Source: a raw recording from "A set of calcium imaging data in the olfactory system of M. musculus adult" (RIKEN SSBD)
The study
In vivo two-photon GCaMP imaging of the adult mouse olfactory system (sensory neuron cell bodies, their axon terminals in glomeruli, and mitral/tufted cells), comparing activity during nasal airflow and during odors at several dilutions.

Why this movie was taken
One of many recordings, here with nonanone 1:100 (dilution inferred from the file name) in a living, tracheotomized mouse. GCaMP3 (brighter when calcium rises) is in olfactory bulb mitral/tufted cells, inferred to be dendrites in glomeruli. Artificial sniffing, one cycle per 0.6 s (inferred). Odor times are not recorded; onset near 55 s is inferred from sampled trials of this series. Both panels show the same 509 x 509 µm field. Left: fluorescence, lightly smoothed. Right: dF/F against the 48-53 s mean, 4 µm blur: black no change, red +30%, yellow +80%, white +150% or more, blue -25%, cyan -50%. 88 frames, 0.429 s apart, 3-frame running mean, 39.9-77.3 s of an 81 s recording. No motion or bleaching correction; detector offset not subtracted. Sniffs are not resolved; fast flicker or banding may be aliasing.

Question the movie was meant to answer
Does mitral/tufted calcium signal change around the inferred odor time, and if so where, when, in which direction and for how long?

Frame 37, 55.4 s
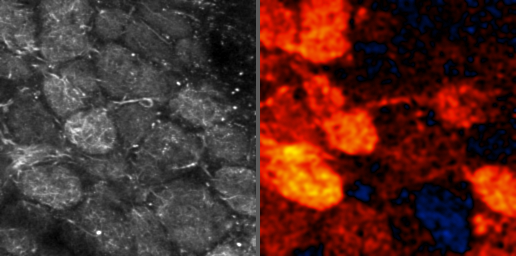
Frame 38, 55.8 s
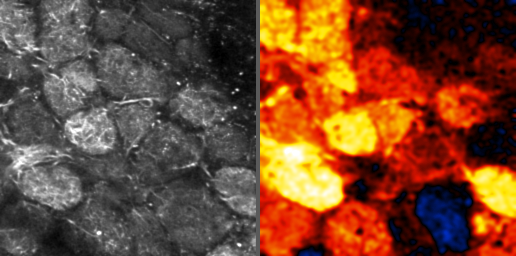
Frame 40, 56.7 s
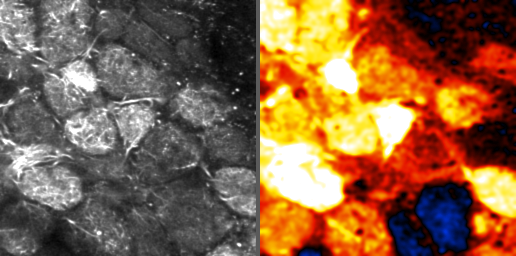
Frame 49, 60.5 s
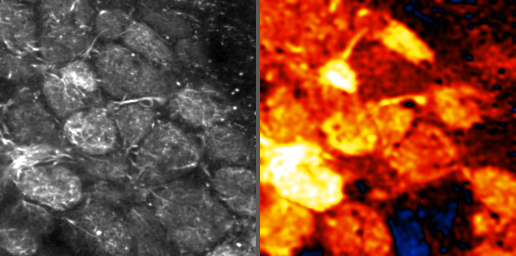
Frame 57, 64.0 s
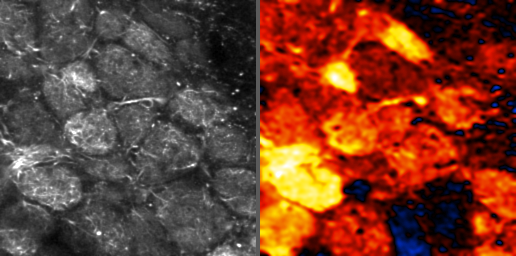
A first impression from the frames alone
Adjacent suppressed glomeruli: the one that escapes suppression rebounds at offset, the one suppressed longest does not. The large glomerulus dips to about -10% from 55.4 s, returns to reference by about 58.8 s while neighbours stay strongly active, then rises to about +20% at 67.8-68.7 s as drive falls elsewhere. Its narrow neighbour starts slightly raised, turns low by 56.7 s, stays near -6 to -8% until about 67.4 s, and only returns to reference. Simple rebound or release from inhibition would predict the larger offset rise where suppression lasted longest, but the opposite is seen. The large glomerulus may receive early inhibition plus separate offset excitation, for example from axons silenced by odor and recovering, while the narrow one simply loses input. That mechanism is inference; the traces are visible and follow glomerular borders.

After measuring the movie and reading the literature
Neighbouring glomeruli differ when an odor ends
In one mouse, a glomerulus that dimmed only for the first 2 to 3 seconds of an odor flared when the odor apparently ended (3 of 3 trials), while its neighbour, dim for about 10 seconds, never rose above its starting level; the cause is unknown.

The tests that would establish a mechanism could not be run: there are no other odors or durations, no valve record, no sensory-axon imaging and no receptor block. What follows describes one pair of glomeruli in one animal, in 3 of 3 trials.

Most glomeruli in this field brighten strongly to nonanone. Two neighbours at the bottom do not. The large one darkens to -12 to -14%, spends 2.2-2.6 s below -5%, returns near reference, and about nine seconds later flares to +19 to +27%, peaking at 68.3 s in every trial. The narrow one spends 9.5-10.8 s below -5%, averaging -11 to -14%, and never rises above reference at offset in this measure.

The contrast at offset is real. The large jump exceeds its pre-odor range in 3 of 3 trials; the narrow jump stays inside its own, rather wide, range in 3 of 3. Equal-size patches separate the two in every trial, only barely in this movie. Motion, saturation, repeated frames and border bleed do not explain it. Some details failed: the narrow one's early brightening exceeds noise in only 1 of 3 trials and may be leaked light, and its return to reference occurs in only 1 of 3.

A rebound graded by how long calcium was low is contradicted by this pair. One glomerulus that was excited throughout also rises at offset in 3 of 3 trials, a second in 2 of 3; the other eight regions measured do not. Suppression is therefore not required for an offset rise here. But calcium at reference does not prove that inhibition ended. If a fifth of the neighbours' signal leaks in, the large glomerulus is still 2 to 7% below reference on its plateau, so its escape may be partial. Excitation masked by inhibition and released at offset is my preferred cause; a simple version predicted held-out trials poorly (R2 0.29). Receptor-level release, falling concentration and an airflow transient remain open.

The ingredients are known. The nearest paper opened, PMC3578271, reports inhibited and OFF responses, with rebound in 4 of 7 inhibited cells and variable in size. Suppressed and excited-then-suppressed glomeruli are in PMC8059884. What remains new is the comparison of two adjacent mitral/tufted glomeruli by suppression duration and offset amplitude, from a single pair. The source paper could not be read and may plot these traces.

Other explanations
1. Masked excitation unmasked at offset (about 45%, untested). For: rise begins in the same frame as an excited neighbour's fall; leakage correction suggests the large glomerulus may still be partly suppressed on its plateau. Against: static two-trace model R2 0.29.

2. Separate offset excitation from the receptor layer: release from odor block, falling concentration, or an airflow transient at valve closure (about 35%, untested). For: reproducible and border-locked. Against: no axon data; a valve puff should also act at onset, where this glomerulus dips, although inhibition could hide it.

3. Intrinsic or circuit rebound that differs between glomeruli (about 15%). For: rebound varies between cells in print (PMC3578271); hidden inhibition could persist through the plateau. Against: 9 s between visible dip and flare. Only duration-graded rebound is contradicted, by one pair.

4. Artefact (under 5% for the large flare). Against: motion, border, haze, patch and repeat checks. For the narrow glomerulus's early brightening, leakage is a live explanation: it vanishes or reverses at 20% leakage in 2 of 3 trials.

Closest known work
Nearest opened: PMC3578271. In vivo juxtaglomerular cells and glomerular regions: 87% ON, 11% INHIBITED, 2% OFF of 91 responding regions; 4 of 7 inhibited cells rebound after odor, variably. Same: OFF and inhibited responses, non-uniform rebound. Differs: dye-loaded juxtaglomerular cells, not mitral/tufted GCaMP; no adjacent pair compared by suppression duration in the passages read. What is left as new is only that comparison, in one pair.

PMC8059884 (opened): glutamate and calcium on mitral/tufted cells; suppression 7.2% and biphasic 3.5% of pairs in glutamate; suppressed calcium usually comes with reduced glutamate. No offset flare in the passages read.

PMC11908152 (opened): suppressed and non-monotonic mitral/tufted glomeruli; amplitudes during odor, no offset analysis in the passages read.

PMC8127944 (opened): mitral/tufted glomeruli in plumes; cites excitatory rebound in tufted cells (Cavarretta 2018) and leaves onset and offset out of its correlation.

PMC13116878 (abstract only): basal glomerular activity driven partly by airflow.

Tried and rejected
Motion: rejected; drift at most 1.4 px and of opposite sign in 7 and 8; raw and corrected offset values agree (25.4/25.4, 18.1/18.1, 18.1/17.9). Repeated frames or saturation: none / 0.1%. Bleeding into narrow ROI: eroded ROI gives the same pattern. Haze: vessel and neighbour subtraction both leave the large flare. Chance: large flare outside null 3 of 3; narrow jump inside null 3 of 3.

Processing: the 3-frame running mean and dF/F cannot create opposite signs in adjacent regions, but they blur onset by about 0.4 s, so exact frame order is not claimed. The clip ends at 77.3 s, so late recovery is cut off. A single optical plane cannot exclude out-of-focus light.

Did not hold up: narrow early brightening (1 of 3 beyond null); narrow return to reference (1 of 3); static balance model; offset rise in y79,x130 (2 of 3). Large first-three-frame dip step exceeds its own null in 2 of 3 (-6.0/-7.3/-9.3 vs -6.9); in trial 9 it was still deepening. Fading after 71 s in 9 and 8 was not interpreted.

